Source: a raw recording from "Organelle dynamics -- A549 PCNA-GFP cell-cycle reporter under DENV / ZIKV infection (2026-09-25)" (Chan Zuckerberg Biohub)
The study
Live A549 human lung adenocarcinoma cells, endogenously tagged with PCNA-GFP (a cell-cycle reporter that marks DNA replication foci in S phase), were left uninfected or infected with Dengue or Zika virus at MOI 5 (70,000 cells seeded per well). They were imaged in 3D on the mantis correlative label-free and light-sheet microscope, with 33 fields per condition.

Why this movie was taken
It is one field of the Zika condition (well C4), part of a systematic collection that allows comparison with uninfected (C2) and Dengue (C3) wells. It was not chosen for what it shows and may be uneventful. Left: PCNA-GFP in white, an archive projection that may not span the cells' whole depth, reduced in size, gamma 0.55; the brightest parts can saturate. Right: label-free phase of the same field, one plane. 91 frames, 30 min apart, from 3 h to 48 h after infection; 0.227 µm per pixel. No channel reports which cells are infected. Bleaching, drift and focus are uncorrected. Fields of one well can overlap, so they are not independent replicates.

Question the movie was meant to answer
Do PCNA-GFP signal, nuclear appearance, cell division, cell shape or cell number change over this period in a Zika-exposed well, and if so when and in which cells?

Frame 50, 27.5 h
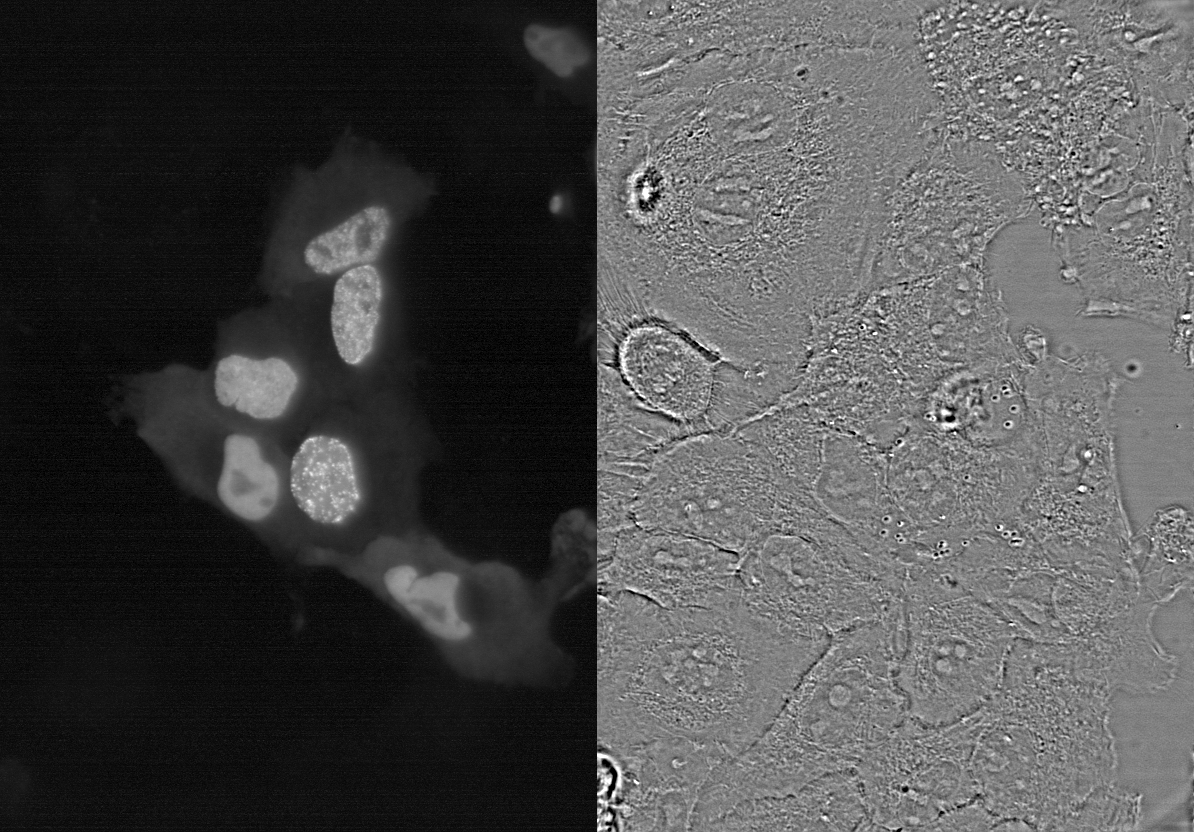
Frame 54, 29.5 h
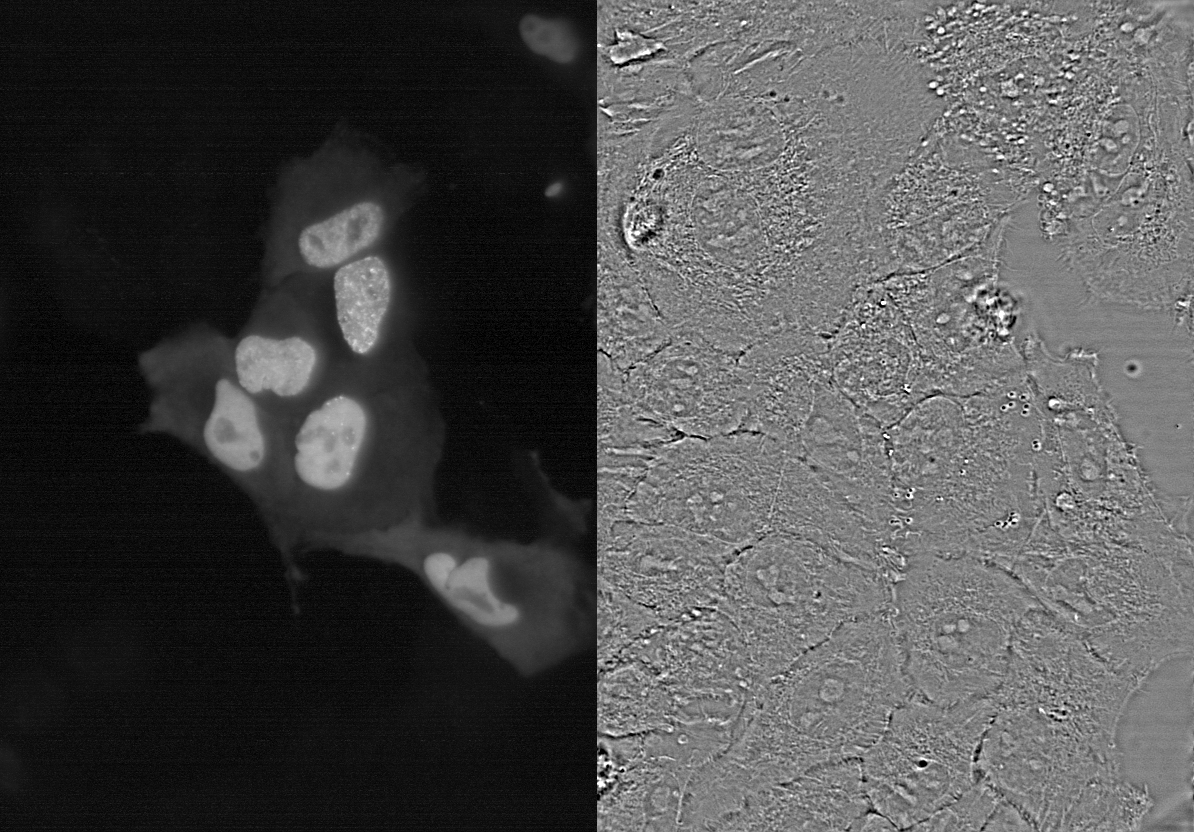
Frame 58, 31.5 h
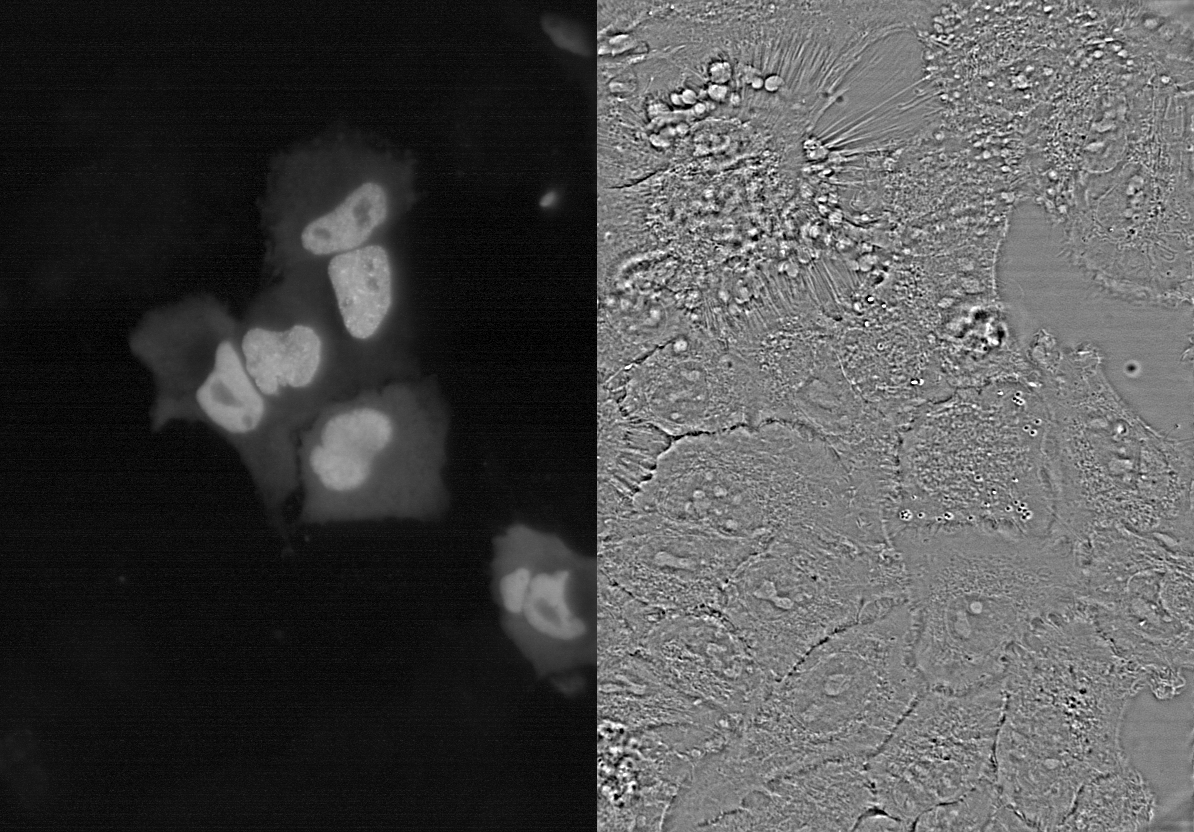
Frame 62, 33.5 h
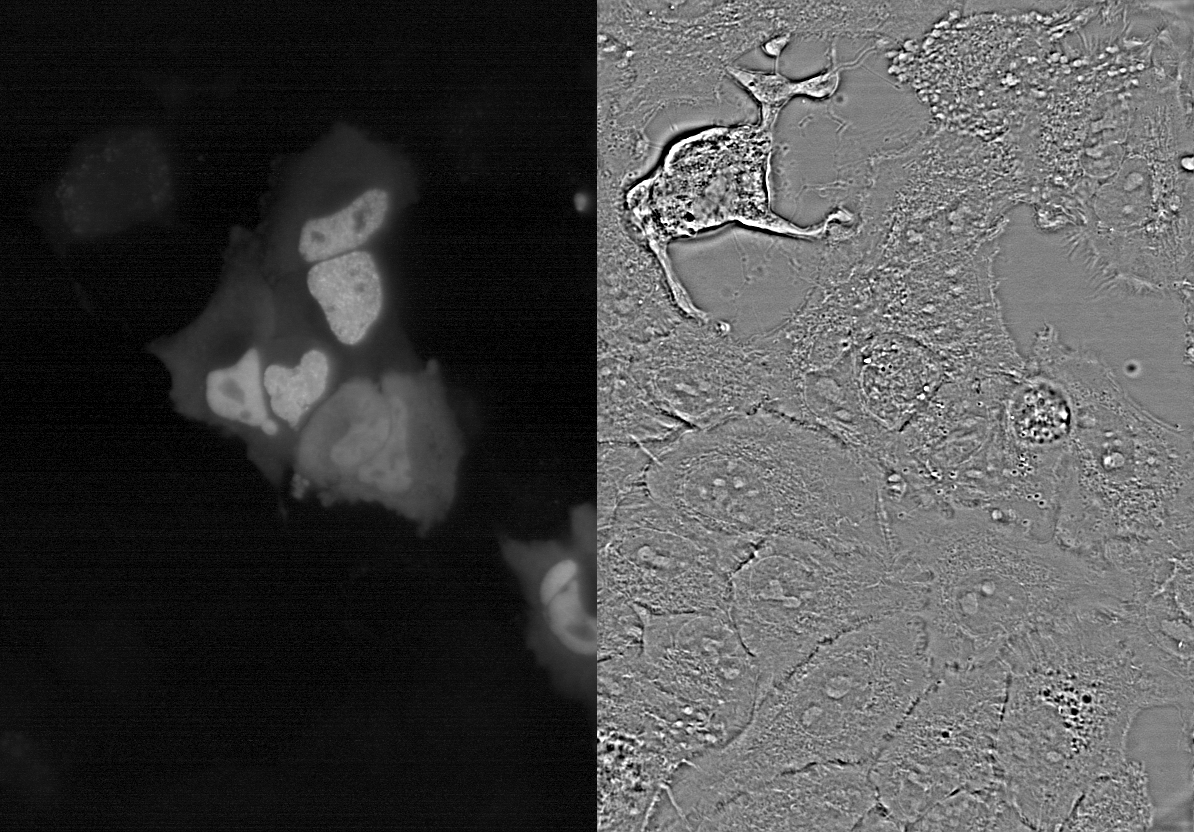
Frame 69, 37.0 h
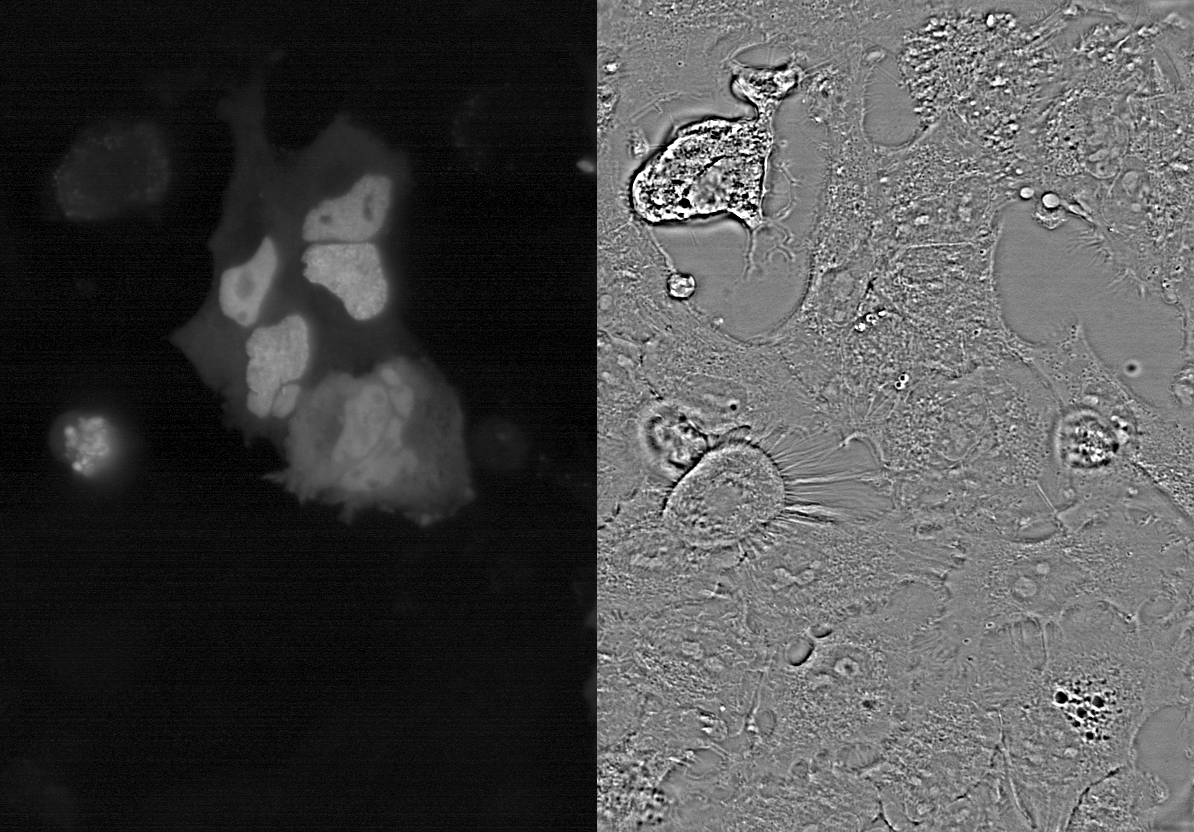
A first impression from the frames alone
Sisters that entered S 6 h apart lose foci contrast over the same window. Seen: one sister loads foci by 20 h and the other at 26 h, yet both fade from about 29.5 h. The later one becomes smooth by 37 h, and neither shows a coarse late pattern or divides. The late entrant's bright pattern lasted only a few hours. The central nucleus shows very sharp clumps at 28.5 h, which argues against simple defocus. Inference: a cell-intrinsic S-phase timer predicts endings staggered by about 6 h, so near-coincident fading hints at a shared event such as a stress response, accumulated light damage, infection timing or a signal between touching cells. Gradual bleaching could contribute.

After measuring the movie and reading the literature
Some Zika-well nuclei lose replication spots before finishing
In three fields of one Zika-exposed well, 7 of 10 measurable cells that began copying their DNA lost replication-spot contrast below anything in 13 uninfected cells, but the matching fade of two touching sisters is a single coincidence, and neither infection nor the cause could be tested.

Three tests come first because they limit everything below. No channel shows infection, DNA synthesis was not measured, and raw 3D stacks were not available; each condition is one well. The common-clock test came out unsupportive.

In uninfected cells PCNA foci load abruptly, spread, coarsen into late clumps, vanish, and the cell divides. In the main field two touching sisters load foci at 20.0 and 26.0 h. Both lose them with no late clumps, and neither divides. Half-loss falls at 30.5 and 31.0 h, so a six-hour stagger becomes half an hour. But the lower sister steps down between 29.5 and 30.0 h, while the upper declines from the moment it loads.

Part of that coincidence may be optical. All measured nuclei brightened slightly at 29.5-30 h and the nuclear edge index had fallen. The smooth neighbours that did not change have no foci to blur. The upper sister, which has foci, shows no step. The central cell lost its contrast for one frame at 28.0 h and regained it. Projection over limited depth could add to the decline of dim, lobed nuclei. It does not easily explain loss lasting 18 h in the lower sister, or late clumps being resolved in the central cell but never in the sisters.

A shared event is also weak on other grounds. A third nucleus dropped at 22.5 h without a late pattern, and the central cell finished normally and divided. Over eight fading nuclei the slope of fade time on entry time is 0.68 (-0.02 to 1.08), with less spread by elapsed time than by clock.

The sturdier result is the missing late pattern. The late-to-early contrast ratio was 0.39-0.77 in 7 of 10 measurable Zika entries and 0.83-2.37 in 13 of 13 uninfected. The late-rise test was met by 2 of 12 Zika, 13 of 14 uninfected and 3 of 4 Dengue entries. Against it: three Zika entries lie in the uninfected range, the gap is narrow, one Dengue cell scored 0.68, the criterion was set after seeing traces, cells are not independent, and no uninfected cell entered between 13 and 28 h. Seven of eight uninfected entries at 29-35 h made late patterns, so light alone is unlikely.

I infer, without having tested it, that some cells abandon S phase as infection or its stress advances. The nearest paper I opened shows foci dissolving under hydroxyurea in minutes; Zika disturbing the cell cycle is known. The probably closest paper could not be opened, and no source paper exists.

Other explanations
1. Shared event or contact signal at about 30 h in the two sisters (0.15). For: half-fades 0.5 h apart, touching. Against: L steps while U decays; A faded 8 h earlier; C ended S at that time with a normal late pattern; n = 1 pair.
2. Optical or projection change (0.15 as main cause of the two-sister timing). For: field-wide brightening and lower edge index at 29.5-30 h coincide with L's step; U is dim, nuclei become lobed and crowded, the projection may miss depth. Against: U has no step, the loss persists for 18 h, and late clumps never appear although C's are resolved.
3. Sickness, crowding or a well difference not due to virus (0.15). other2 t9 fades at 32 h and its track ends at 35 h. One well per condition cannot exclude it.
4. Light damage alone (0.05); light plus infection remains open. Against: 7 of 8 uninfected entries at 29-35 h made late patterns.
5. Normal S end with the late pattern missed between frames (0.05). Against: seen in 13 of 14 uninfected entries at the same sampling; L and A do not divide afterwards.

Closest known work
Nearest opened: PMC11765805 (passages). Hydroxyurea dissolves live PCNA foci with a half-time near 2 min as DNA synthesis drops. Same: loss of foci in mid-S as a live readout. Differs: drug, minutes, reversible, no virus. Left as new: the slow or one-step persistent loss without late pattern in a virus-exposed well, cause unknown.
PMC9093132 (passages): Zika in neural progenitors, DNA damage, poor Chk1/Chk2 activation, unscheduled mitotic entry. Same: virus disturbs the cell cycle. Differs: other cells, forced mitosis rather than no mitosis, no PCNA timing.
PMC9606669 (passages): Zika in A549 and DNA-PKcs; passages read contain no S-phase imaging.
Abstracts only, not opened: PMC5133962 (Zika, p53 and arrest in neural progenitors), PMC5464964 (endogenous PCNA reporter), PMC10653888 and PMC8265652 (dengue/Zika stress responses).
Not available: PMC6798117, Hammack 2019 (cited). I recall S-phase arrest by Zika in neural progenitors; unchecked, and probably the closest result.

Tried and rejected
First seeded segmentation swapped or merged touching nuclei; its N trace is not used and its C trace only where the images agree. The next tracker broke on coarse foci; a check replaced it. Tracks of L and A merge with neighbours in some frames (L 32-33.5 and 36 h; A 32-33 h), which carry no weight.
Tracks were chosen by hand from tracker output. Left out as too short, entry unseen or incomplete: uninfected other6 t5, t16, t17 and other7 t15; Zika other4 t24, t25. Ratio not measurable in other2 t9 (fades, dies), other2 t12 (film ends) and other7 t0 (track breaks).
Common-clock test not supported. I withdraw my earlier use of two neighbouring uninfected cells in other7 (entries 4.5 and 8.5 h) as sisters: their shared division was not filmed. I also withdraw the claim that smooth neighbours exclude a focus change. C's one-frame loss at 28.0 h is unexplained.

